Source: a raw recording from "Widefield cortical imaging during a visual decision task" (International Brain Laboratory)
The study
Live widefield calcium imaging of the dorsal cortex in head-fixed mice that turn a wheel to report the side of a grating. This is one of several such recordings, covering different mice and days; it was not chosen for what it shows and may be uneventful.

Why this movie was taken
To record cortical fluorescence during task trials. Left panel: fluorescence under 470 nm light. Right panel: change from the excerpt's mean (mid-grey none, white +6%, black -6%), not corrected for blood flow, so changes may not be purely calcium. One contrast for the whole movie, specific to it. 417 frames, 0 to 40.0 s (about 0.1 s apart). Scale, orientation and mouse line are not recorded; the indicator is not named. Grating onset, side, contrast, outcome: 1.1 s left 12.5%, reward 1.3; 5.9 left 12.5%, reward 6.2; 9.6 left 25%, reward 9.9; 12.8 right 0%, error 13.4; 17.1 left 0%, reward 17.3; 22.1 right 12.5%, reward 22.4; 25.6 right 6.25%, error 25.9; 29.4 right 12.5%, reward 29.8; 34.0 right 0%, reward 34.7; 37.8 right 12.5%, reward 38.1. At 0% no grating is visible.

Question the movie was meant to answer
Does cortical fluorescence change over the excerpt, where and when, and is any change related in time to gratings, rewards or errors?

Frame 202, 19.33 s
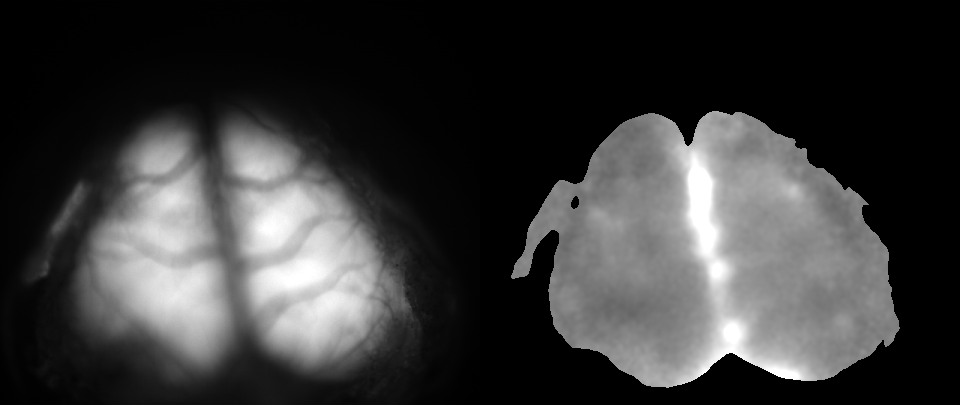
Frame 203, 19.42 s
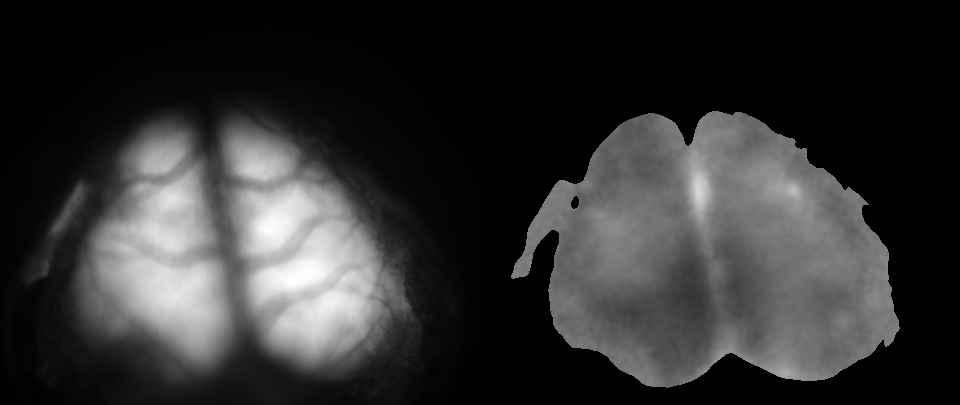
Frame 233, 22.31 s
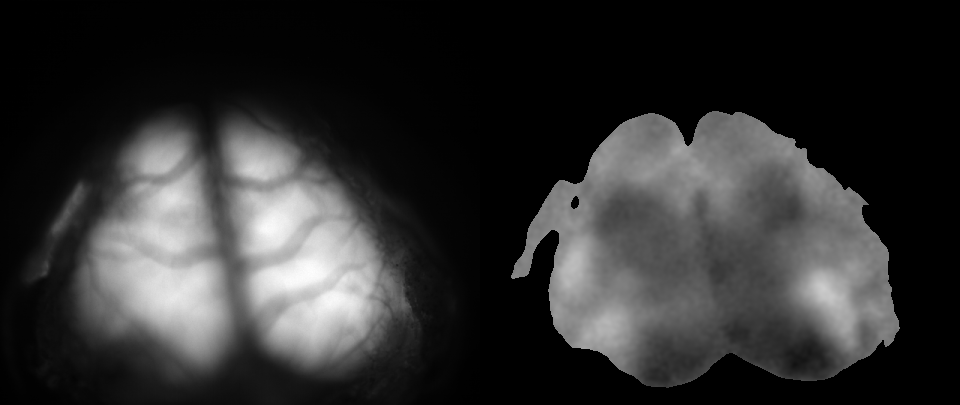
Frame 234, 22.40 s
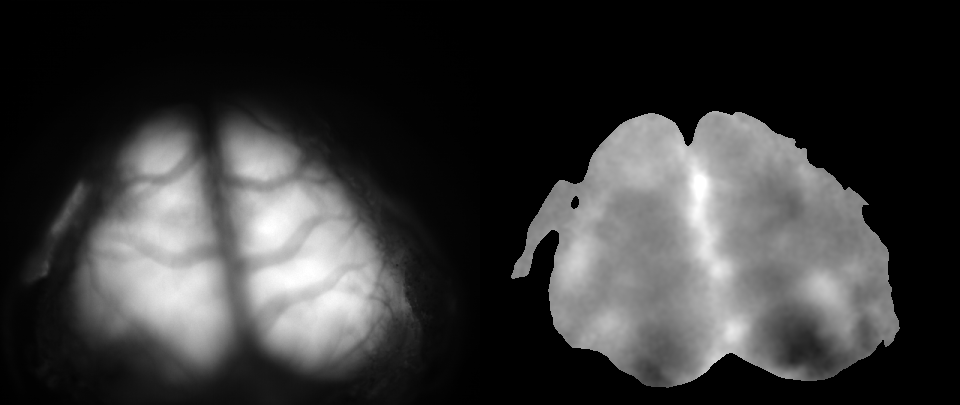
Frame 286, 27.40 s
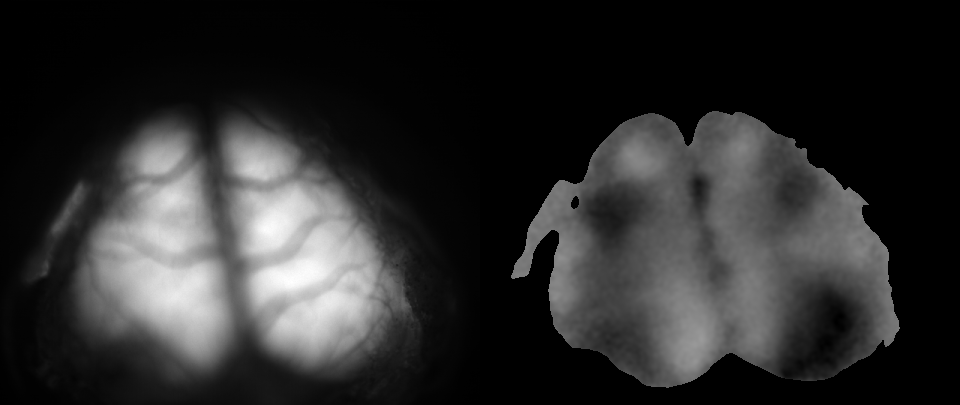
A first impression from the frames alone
Medial frontal cortex appears to swing opposite to frontolateral cortex: relatively high before trials, relatively low after outcomes. The notes describe frontolateral against posterior exchange. The contact sheets suggest a second, purely frontal exchange. Two round medial frontal patches stand above their surroundings at 17.12, 23.94 and 27.40 s (also 34.23 s), when frontolateral cortex is low. Paired or partly paired dips sit at about the same places soon after outcomes, at 2.21, 6.83, 10.19, 13.65 and 18.27 s, and partly at 22.79 and 38.85 s. Known: medial secondary motor cortex is implicated in action preparation and choice in rodents. Inference: premotor cells may stay engaged while the wheel is held and be released or inhibited once lateral sensorimotor cortex takes over. Blood stealing between neighbouring areas, or contrast against a changing surround, could mimic it. It is judged by eye from sparse frames and is weak at 9.13 and 37.69 s.

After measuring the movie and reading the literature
Medial frontal cortex dips only relative to neighbours
Around each trial's outcome, a small area on each side of the front of one mouse's cortex looks brighter than its surroundings just before and darker about half a second after, mostly because it brightens and fades on a different schedule from its neighbours (or because of blood flow, which was not corrected), not because it swings the opposite way.

Two things the finding needs could not be tested: blood flow (no violet channel) and movement (no wheel, lick or video data). One thing it claims came out against it: medial and frontolateral fluorescence do not move oppositely. They correlate positively (0.38 to 0.62), and at outcomes the medial patches brighten by nearly 3 points. During their 'dark' phase they are below baseline in only 1/9 and 2/9 trials.

What is real is a relative swing. Against a ring of vessel-free cortex, motion-corrected contrast falls from before to after the outcome in 9/9 trials on each side (-0.81 and -1.31 points), and again in 9/9 on each side on two untouched days of the same mouse. It is highest about 0.3 s before the outcome, lowest about 0.5 s after and gone by about 1.5 s. It holds in the unclipped left panel. I claim it for this mouse only: in three other mice, with approximate sites, it is one-sided, weak or absent. Nor is it wholly special: 4-11% of random cortical discs fall in every trial too.

The best explanation is that the two areas share one response with different time courses. Frontolateral cortex is centred later in 8/9 trials on the left (p=0.024) and 7/9 on the right (p=0.18) here, clearly on 25 May (9/9, 8/9), and unevenly on 24 May (5/8, 7/8, peak times split). A brief response beside a longer one looks like a reversal. But timing is not the whole account: regressing frontolateral signal alone leaves -0.29 and -0.55, and the sinus alone removes a third to two thirds of the dip, so blood may contribute much. All shared signals together leave -0.01 and -0.32. The small right-sided remainder recurs on all three days and is the only hint of active inhibition.

'High before trials' is weak (6/10). The dip follows both errors, so reward is not required; gratings, turns and outcomes lie too close together to separate.

Could processing have made it? Subtracting the excerpt mean cannot change within-trial timing, and clipping and motion do not explain it. The eye's comparison with a changing surround makes a relative lag look like an opposite swing, and 0.1 s sampling makes lags of 0.1-0.2 s only one or two frames.

Early secondary motor activity before widespread motor activity is known in a wheel task (PMC8324299) and before licks (PMC8186564). What remains is a small, reproducible relative dip in one mouse, worth a check with blood correction and wheel and lick times.

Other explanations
1. Blood flow, including the sinus and its scattered glow, as main cause or large share (about 25%, raised). For: uncorrected 470 nm light; sinus swings locked to outcomes; regressing the sinus alone removes about a third to two thirds of the contrast dip in all three movies. Against: the dip remains after sinus regression in 7-9 of 8-9 trials per side, survives removal of vessels and a 22-px midline strip, and a fall by 0.5 s with recovery by 1.5 s is fast for blood (established knowledge). The sinus trace also carries real global and motion signal, so this does not separate them.
2. True push-pull: medial premotor inhibited when lateral cortex takes over (about 12%). For: right-sided residual after full regression in all three movies (-0.32, 6/9; -0.31, 8/8; -0.26, 7/9), and on 24 May raw values below baseline in 5/8 on each side. Against: positive raw correlation, raw rise at outcome, left residuals near zero (-0.01, -0.09, -0.11), below baseline only 1-2 of 9 on the other two days.
3. Brain motion, edge brightness or added light as sole cause (about 5%). Against: survives 1/F and gradient regression and holds in absolute fluorescence (8/10 left, 10/10 right).
4. Contrast against the lateral surround only. Partly true; but the dip holds against anterior cortex in 6/6 site-movies (p<0.001) and medial cortex in 5/6 (p<0.03; left main p=0.058).
5. Chance or site selection (about 3%). Sites were chosen from main-movie frames but replicate on two untouched days. Against that comfort: 4-11% of random discs are also negative in every trial.

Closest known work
Nearest: PMC8324299 (opened, passages), a wheel-turning visual choice task with widefield imaging. Same: stimulus activity reaches MOs at about 98 ms, then widespread bilateral activity before movement, strongest in primary motor and somatosensory cortex; captions mention time courses by region (Figure 2 and its supplement 1). Left as new: only the small bilateral patch that is relatively dark about 0.5 s after the outcome, not described in the passages seen. PMC8186564 (opened): lick-aligned activity earliest in MOs and other anterior and midline areas (320-360 ms before the lick), then global; no local reversal seen. PMC9631115 (opened): wheel task, learned medial prefrontal responses to the stimulus. PMC8285666 (opened): frontal excitation with brief orofacial decrease, so frontal-orofacial opposition with the signs reversed and before a delay. PMC12408363 (opened): dataset family, prior decoding.

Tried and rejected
Opposite swing by raw correlation: rejected. Change in global+sinus residuals of the raw patch signal: none (-0.10, p=0.88; -0.01, p=1.0). Patch minus cortex mean in the main movie: left +0.02, right -0.42, so the left dip exists only against near neighbours. Motion, 1/F or vessel artefact as sole cause: rejected. Lateral surround alone: rejected. Display clipping: rejected, result holds in the left panel. Outcome-specific: contrast is negatively coupled to frontolateral signal over the whole excerpt (-0.68 to -0.75, zero lag) and is low at some frontolateral peaks away from outcomes (33.3 s, -1.42). Alignment to gratings also gives a dip (main 7/9 and 8/9, 9/9 on the other days), so grating, movement and outcome cannot be separated. Uniform lag: rejected, cross-correlation lag is 0.19, 0 and 0.38 s on the three days. Pre-grating rise: inconsistent in the main movie (-0.03), larger on 24 and 25 May (0.41, 0.73). Other mice: mixed.

